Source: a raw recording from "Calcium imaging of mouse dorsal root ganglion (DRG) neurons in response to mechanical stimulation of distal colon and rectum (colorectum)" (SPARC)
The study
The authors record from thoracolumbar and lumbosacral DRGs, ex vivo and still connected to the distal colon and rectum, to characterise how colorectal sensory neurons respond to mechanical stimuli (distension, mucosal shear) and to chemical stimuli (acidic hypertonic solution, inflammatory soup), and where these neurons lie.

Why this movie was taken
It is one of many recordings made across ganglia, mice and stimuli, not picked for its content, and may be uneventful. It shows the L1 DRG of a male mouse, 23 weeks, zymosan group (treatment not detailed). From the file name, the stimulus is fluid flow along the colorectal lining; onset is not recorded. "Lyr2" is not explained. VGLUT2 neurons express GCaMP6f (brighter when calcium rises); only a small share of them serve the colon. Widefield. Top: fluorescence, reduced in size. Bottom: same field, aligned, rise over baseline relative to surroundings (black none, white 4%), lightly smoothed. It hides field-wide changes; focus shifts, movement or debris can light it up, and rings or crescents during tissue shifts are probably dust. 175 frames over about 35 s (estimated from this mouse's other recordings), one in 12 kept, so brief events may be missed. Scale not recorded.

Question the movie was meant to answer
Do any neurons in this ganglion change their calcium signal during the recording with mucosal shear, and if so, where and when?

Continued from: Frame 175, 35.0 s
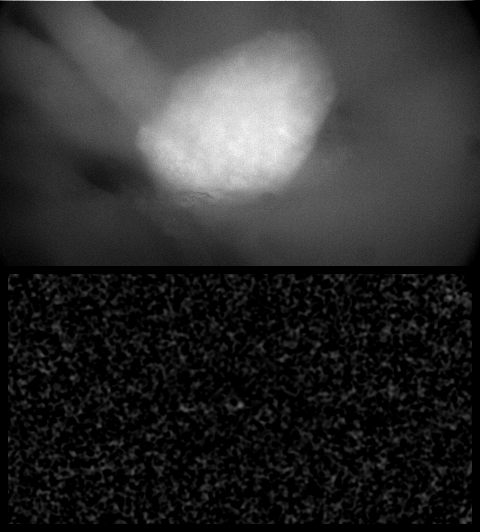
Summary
Dorsal root ganglion neurons carry signals from peripheral tissue to the spinal cord. Spikes that reach the soma open voltage-gated calcium channels and brighten GCaMP6f, then pumps, exchangers and stores clear the calcium. In this L1 ganglion nearly all somata stayed quiet. Two were raised at the start: the more central one lost half its signal by about 3 s and the rest over several seconds, while the other declined slowly from about 7 s to its lowest level near 20 s, then partly returned after about 31 s. A third neuron, beside the brightest soma, switched on between 7.2 and 7.6 s, held a plateau of about 8% in its own fluorescence until about 13 s, then declined, slowly at first, to background by about 21.5 s. The brightest soma showed a modest, slow rise that peaked near 10 s and faded by about 20 s. A separate neuron near the end farthest from the trunk rose weakly at 27–29 and 32.5–34.5 s. Diffuse bands at 9–11.5 s came from a field-wide dimming, and arcs from dust during small tissue shifts; neither was firing.

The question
Partly answered. One neuron clearly changed its calcium: the soma beside the brightest cell is undetected at 0.0 s, switches on by 7.6 s, is high at 9.5 and 13.5 s, and is almost back to background at 20.7 s. It stayed compact and in place while small shifts and the dimming came and went, so displacement is a poor explanation. The far-end neuron also fired weakly twice, and the long-raised neuron faded and partly returned. The brightest soma and the central spot are less certain. Whether shear caused any of this is not answered, because flow onset is unknown, there is one trial, and no neuron is shown to innervate the colon. In a companion recording of the same field, probably during graded distension, the far-end and long-raised neurons were active too, so their activity is not specific to shear; the third neuron was flat there.

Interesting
1. The third neuron was active in the shear recording but not in the companion recording. Mucosal afferents are defined by responding to luminal shear and not to distension [PMC6513768], so it is a candidate, but with one recording of each and no stimulus times this is weak evidence. Mucosal afferents usually give a brief burst to light stroking [PMC6288476]; its plateau of about 5 s and decline of about 8 s would need continuing flow, prolonged firing or slow clearance. Repeated, time-stamped flow and distension with spike recording would test it.

2. The brightest soma's rise overlapped its neighbour's, but it was already present before and did not step up when the neighbour switched on. Scattered light and direct coupling are therefore poor explanations, even though colonic inflammation is known to increase gap-junction coupling among satellite glia in other ganglia [PMC4602093]. Slow independent firing is more likely. Confidence is low to moderate. Confocal imaging would test it.

3. Two somata were raised at the start, and two neurons, the long-raised and the far-end cell, were active on more than one occasion. This could be ongoing firing, perhaps sensitisation in the zymosan group. Confidence is low to moderate. Recordings without flow, saline controls, and blocking the peripheral nerve, which revealed the true calcium baseline of spontaneously active neurons in inflamed mice [PMC11017743], would test it.

